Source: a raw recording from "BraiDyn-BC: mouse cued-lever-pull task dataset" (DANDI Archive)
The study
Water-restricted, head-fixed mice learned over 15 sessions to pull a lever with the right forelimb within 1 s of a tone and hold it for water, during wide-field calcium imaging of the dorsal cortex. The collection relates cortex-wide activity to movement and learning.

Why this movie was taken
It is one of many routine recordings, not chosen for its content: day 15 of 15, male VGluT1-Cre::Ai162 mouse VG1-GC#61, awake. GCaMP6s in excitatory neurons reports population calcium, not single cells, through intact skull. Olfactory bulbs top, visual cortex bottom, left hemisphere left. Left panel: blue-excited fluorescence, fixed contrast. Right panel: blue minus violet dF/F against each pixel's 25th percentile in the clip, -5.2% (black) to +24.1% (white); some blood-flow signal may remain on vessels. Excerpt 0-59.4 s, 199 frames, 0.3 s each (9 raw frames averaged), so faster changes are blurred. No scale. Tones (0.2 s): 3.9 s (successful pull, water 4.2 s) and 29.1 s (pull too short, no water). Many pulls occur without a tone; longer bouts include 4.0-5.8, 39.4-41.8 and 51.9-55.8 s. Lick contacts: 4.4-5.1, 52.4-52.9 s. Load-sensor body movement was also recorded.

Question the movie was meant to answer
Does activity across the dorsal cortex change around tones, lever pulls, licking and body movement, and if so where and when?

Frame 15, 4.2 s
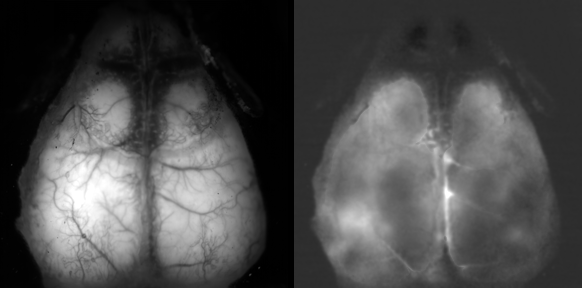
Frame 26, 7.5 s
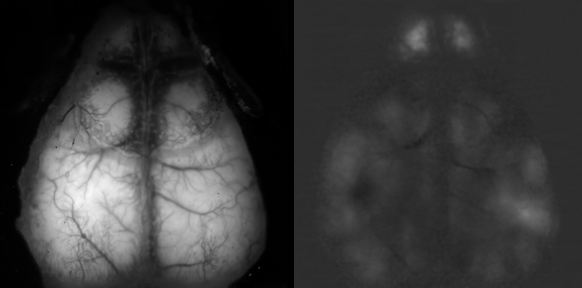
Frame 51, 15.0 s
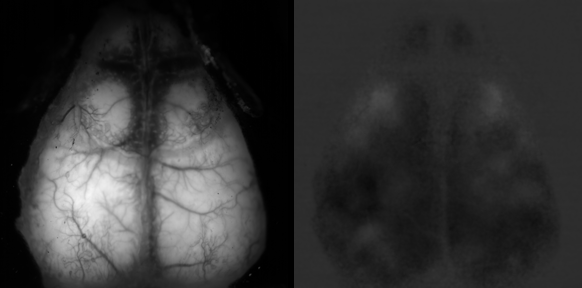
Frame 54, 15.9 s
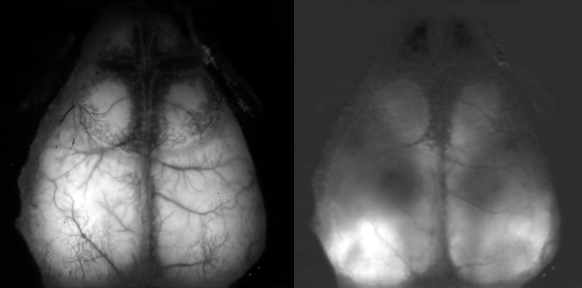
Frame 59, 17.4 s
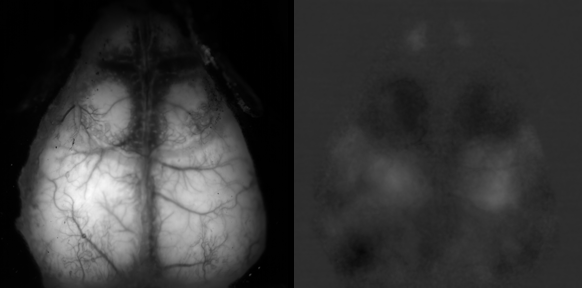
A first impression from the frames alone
A round core inside visual cortex moves separately from the visual tissue around it. Seen in frames: a compact, round low recurs at about the same posterolateral site. It lies inside or beside raised tissue at 4.8, 26.1 and 28.8 s (at 28.8 s a left raised rim surrounds it), and as a weaker centre in the left flare at 20.1 s. It stands alone at 17.4 s and 27.0 s on the left, and appears on both sides at 18.6 and 21.9 s. The notes treat visual cortex as one unit, with only passing mention of a 'spot'. Inference: the core could be part of primary visual cortex, or one retinotopic zone, suppressed while surrounding higher visual areas stay active. Eye position, eyelid closure or an internal state could set this. A fixed vascular or correction artefact is the main alternative.

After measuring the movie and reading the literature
Small visual cortex patch briefly differs from its surroundings
In one mouse, a small patch towards the side of the visual cortex was at times slightly less active, and about as often slightly more active, than the tissue around it, at much the same place in three recordings over two weeks, although it mostly rose and fell with that tissue.

First, what cannot be tested: the movie has no eye, eyelid, atlas or retinotopic data, so neither the area nor the cause of this patch can be settled.

Visual cortex in this awake mouse rises and falls in large, shared swings. Far to the side lies a small patch that at times is less active than the tissue around it. A local low is visible near (60-72, 248-260) at all 8 named times. Once each pixel's fixed offset and gain are removed, 4 of the 8 remain: 4.8, 20.1, 26.1 and 28.8 s, with 26.1 s marginal. Those at 17.4, 18.6, 21.9 and 27.0 s do not, and 21.9 s is clipped by the display. A fixed gain difference may explain those.

The patch is mostly not separate. It correlates with its ring at 0.98 and rises above it by 3.6 % at 49.5 s. Compact highs are about as frequent as lows: 19 against 24 frames here, 16 against 21 and 20 against 13 in the mouse's other sessions. This goes against a suppressed core. A stronger contrast site lies at (79,228), and the right-hand partner is inconsistent.

What remains is repetition. The densest left low falls within 9 px in 3 of 3 sessions of this mouse (p = 0.026 against random observed minima), though day 8 moves at the widest filter. Maps of lows correlate at 0.44-0.55 in 3 of 3 same-mouse pairs and at most 0.28 in 12 of 12 different-mouse pairs, which were aligned only by small shifts. Persistent optical differences in one skull could contribute. None of 3 other mice was shown to share the site.

Blue fluorescence alone shows the lows and the neighbouring vessel does not outline them, but subtraction supplies about half the contrast at 4.8 s. Frame averaging blurs timing but cannot create a fixed place. Lever pulls made no difference. A delayed relation to body movement (r = 0.47) survived circular shifts in this one clip, with 30 bins and a smallest possible p near 0.04; it is a lead for arousal, not a demonstration. A faster fall after flares appeared in 1 of 3 sessions.

I conclude that this is a small, two-way local component within a mouse-specific mosaic, in 1 mouse. The passages I read of the source paper treat primary visual cortex as one trace. LocaNMF already shows several V1 components, so only the site and its repetition are new. Eye video and atlas masks in the deposit could test the gaze and V1 readings.

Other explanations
1. Gaze, lid or arousal acting on a retinotopic zone: about 25%, can be contained in the main explanation. For: core-ring difference v body movement one 2 s bin earlier r = 0.47, and no one of 25 circular shifts reached it across 5 lags (smallest attainable p about 0.04; 30 bins, one clip). Against/untested: zero-lag r = -0.05; pulls made no difference (-0.05 %, p = 0.87); no eye data.
2. Core decays faster after flares: about 10% as a general rule. Day 5 p = 0.0005 (-0.65 %), but main p = 0.15 and day 8 p = 0.40; derivative or lags of the ring barely improve the fit.
3. Fixed optical or gain difference that deepens lows when the whole region is low: about 20% as the main cause, and plausible for 17.4, 18.6, 21.9 and 27.0 s, which vanish after gain/offset removal. It cannot give 4.8, 20.1 or 28.8 s.
4. Blood flow or correction residue: about 10%. Subtraction deepens 4.2 and 4.8 s; violet is only inferred from two 8-bit panels. Against: blue alone, small violet, no vessel outline.
5. Reader's selection of one piece of an ordinary mosaic: about 45% adequate by itself; overlaps the main explanation.

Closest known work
Nearest: PMC7179949 (LocaNMF; opened at passages). Several components per atlas region in widefield data; two in left V1 have significantly different time courses that an ROI mean discards. Same: independent subregional activity in V1. What is left as new: only this particular site, its two-way deviations and its repetition over 3 sessions of 1 mouse.
PMC5883328 (opened): arousal depolarises then hyperpolarises V1, only hyperpolarises LM. Same: parts of visual cortex diverge with state. Differs: voltage, area-level, running/pupil.
PMC10244179 (opened): LM feedback relatively suppressive at matched, facilitating at offset positions. A possible circuit; differs: photostimulation, cellular.
PMC7366664 (opened): coherent-motion responses vary with elevation within V1. Differs: visual stimuli.
PMC5550430 (opened): focal V1 epileptiform events engage homotopic sites, no surround decreases. Differs: induced, increases.
PMC12894671 and PMC8018737 (5 Hz oscillations): abstracts only, too fast for 0.3 s frames.

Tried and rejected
Fully separate core: rejected, r = 0.98. Low-only core: rejected, highs about as common. Static gain/offset as the whole cause: rejected for 4.8, 20.1, 28.8 s, not for 17.4, 18.6, 21.9, 27.0 s. Vessel outline or violet-only origin: not supported. Faster post-flare fall: 1 of 3 sessions. Pull link: none. Special left-right coupling: ordinary. Set aside: 0.7-0.9 between-session low-map correlation, since frames were chosen at the site; raw densest site (72,238), since static offset contributes. Averaging and display: 9-frame averaging hides faster timing but cannot make a fixed spatial site; 1 px smoothing is much smaller than the 7 px core; the 25th-percentile baseline of a 60 s excerpt can add static offset, and 1:1 violet subtraction can change depth, which is why both were tested; black clipping affects 21.9 s.

